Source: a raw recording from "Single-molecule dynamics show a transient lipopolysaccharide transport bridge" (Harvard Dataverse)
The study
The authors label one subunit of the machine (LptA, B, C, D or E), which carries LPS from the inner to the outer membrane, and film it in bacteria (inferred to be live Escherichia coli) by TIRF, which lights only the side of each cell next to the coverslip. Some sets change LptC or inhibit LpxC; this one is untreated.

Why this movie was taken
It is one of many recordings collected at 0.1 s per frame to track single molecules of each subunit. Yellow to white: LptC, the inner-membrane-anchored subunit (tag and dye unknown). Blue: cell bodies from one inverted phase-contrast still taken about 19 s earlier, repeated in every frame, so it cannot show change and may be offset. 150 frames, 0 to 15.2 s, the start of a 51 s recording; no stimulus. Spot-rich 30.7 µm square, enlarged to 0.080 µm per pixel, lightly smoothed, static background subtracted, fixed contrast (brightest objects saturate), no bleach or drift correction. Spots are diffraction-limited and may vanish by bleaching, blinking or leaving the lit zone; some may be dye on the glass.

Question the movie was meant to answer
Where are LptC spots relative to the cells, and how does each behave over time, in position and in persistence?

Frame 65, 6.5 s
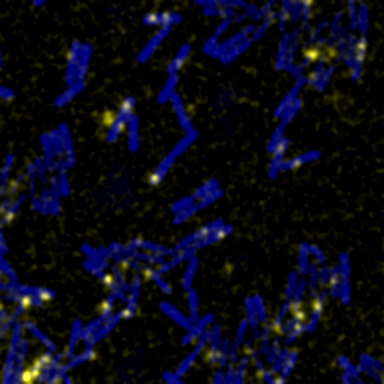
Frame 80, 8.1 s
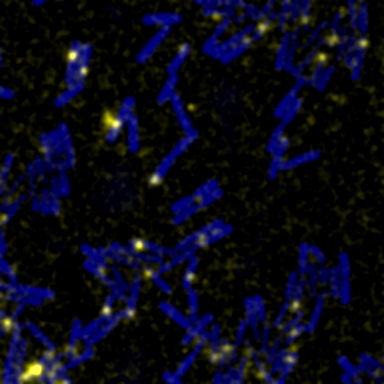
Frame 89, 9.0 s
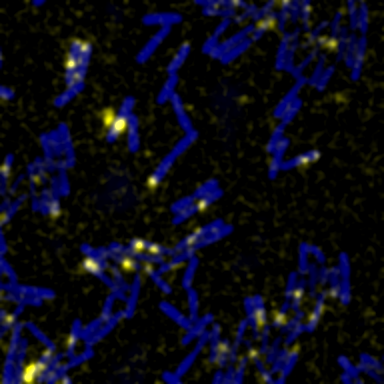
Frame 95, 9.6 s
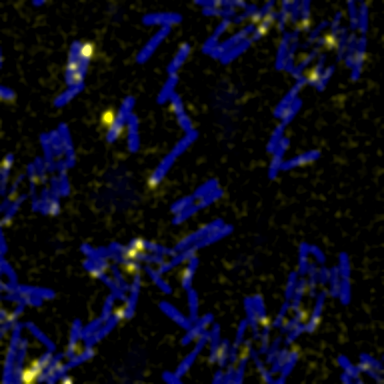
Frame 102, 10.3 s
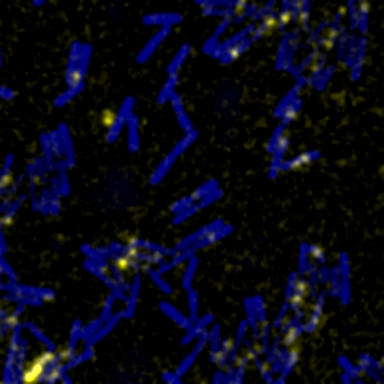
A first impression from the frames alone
LptC stops and sharpens together, a candidate for capture into a bridge. Seen: the signal wanders by about 0.3 µm until 6.9 s, then becomes bright and compact and stays within under 0.05 µm until about 9.8 s. Known: restraint reduces motion blur within an exposure, so peak brightness should rise while total signal stays the same. Inference: stopping plus sharpening fits one mobile molecule being captured, perhaps by a bridge. A second dye lighting up nearby fits too. This is testable from the existing data.

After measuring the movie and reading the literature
LptC spot stops and brightens, without sharpening
In one event in one movie, a wandering LptC signal comes to rest for 2.6 seconds; its total light rises by about half while its width stays the same, so it does not show one molecule sharpening as it is captured.

LptC sits in the inner membrane and helps start the bridge that carries lipopolysaccharide outward. A molecule joining a bridge should stop diffusing. The first reader saw one LptC signal stop and become bright and compact, and proposed capture of one molecule: less blur would raise the peak while total light stayed the same.

The decisive tests could not be run. No partner protein was imaged with it, no binding mutant or LpxC inhibition was listed, and only display-scaled, clipped frames were available. The test that could be run, conserved total light, went against the reader.

The stop is real in this 1 event. A linked signal in the central cluster moves about 0.19 µm per frame in frames 64-71, pauses, then keeps within 0.024 µm in frames 72-85 and at the same site to frame 97, about 2.6 s. Drift is at most 0.2 px, and simulated free diffusion at that speed never stays so still. This assumes that the link follows one object; an exchange would break it.

The sharpening is not confirmed. Width is 3.18 px before and 3.12 px after. The peak clips in most still frames, and display scaling can make a brighter spot look crisp. Total light rises 1.4-1.5 times by mean fitted volume, though only 1.29 times by shorter medians. Blur with clipping does not produce that rise.

Why it brightens is open. Spots in this movie are brighter nearer cell centres, but this one did not move inward by the cell image; the predicted gain is x0.95-1.04, at most x1.16 with a 2-px offset. Two dyes would fit a plateau about twice the median still window, yet a coexisting second spot was not consistently found. Exchange fits the one-frame jump. I put these near 30% (single object brightening for another reason), 40% and 30%.

Stop-like windows are common: 39 in four LptC movies, also in LptB and LptE. But slow diffusion alone gives up to half the LptC rate with the same detector, so the count is not a clean count of captures. Pooled total light is unchanged (x1.03), amplitude x1.10, width x0.98, and releases show similar shifts. Brightening by 1.4 times or more occurs in 6 of 39 and equal dimming in 5 of 39.

The source paper could not be opened; its title already claims transient bridges. Confined membrane proteins in live E. coli are known. What is left is one stop of a known kind, with an unexplained and unrepeated rise in light. Interest is low.

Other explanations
1. One object that stops and is lit more strongly, or whose dye changes brightness (about 30%). For: one continuous link, a ramp, and a dimmer signal apparently leaving. Light does rise toward cell centres in this movie (within-track rho 0.30, about 8% per px). Against: the target did not move inward by the cell image; predicted gain x0.95 with no offset, x1.04 with the fitted local offset, x1.16 at most over shifts of up to 2 px. So the edge-to-centre version is not supported; tilt, depth or dye photophysics are untested.
2. Exchange: the mobile dye leaves or bleaches and a brighter still one lights up nearby (about 30%). For: a one-frame 2-px jump with a rise at 71-72. Against: needs a coincidence; 1 new track of 8 or more frames started in this cell area in 150 frames, the target itself.
3. Motion blur alone: excluded for the rise.
4. Dye on the glass: unlikely; the site is otherwise mostly dark.
5. Drift or focus: no whole-field change.
6. Capture into a bridge, a sub-case of any reading with a real stop: about 10-15% as a claim for this event; no measurement here addresses it.

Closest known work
Nearest opened: PMC5147803 (passages), single-molecule tracking of TonB and FepA in live E. coli, with confined motion and finite-exposure effects modelled. Same: restrained membrane proteins in live E. coli. Differs: not Lpt; no stop-plus-brightness event in the passages read. Left as new: only one LptC example, without a cause.
PMC10842706 (source; attempted, not available): by title, transient Lpt bridges from single-molecule dynamics.
PMC9997658 (abstract only): ExTrack, transitions between immobile and diffusive states in tracks.
PMC11940910 (abstract only): PBPs in B. subtilis with slow and fast states.
PMC12498426 (passages): NMR of LptC; says bridge-forming interactions are transient; cites the source.
PMC11458178 (passages): spin resonance of LptB2FGC; cites the source; no cell tracking in passages read.
PMC12738788 (passages), PMC10794137 and PMC13742822 (opened with find, no match): nothing on LptC tracking found.

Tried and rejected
My own first preference, movement from the cell edge into stronger light, was tested and not supported for this event. Stops as a clean population signal: weakened by the Brownian null. First crop missed the spot and was redone (then 5). Late-plateau fits (90, 93, 95) give false widths from neighbours, so 72-85 is used. The two-emitter fit gave no consistent coexistence. Volume against mobility in the main movie shows no strong trend (8,062-9,044). Time-reversed tracks give similar pooled shifts: amplitude x1.15, sigma x0.95. other3 has very bright still objects, so its brightness by mobility was not used.

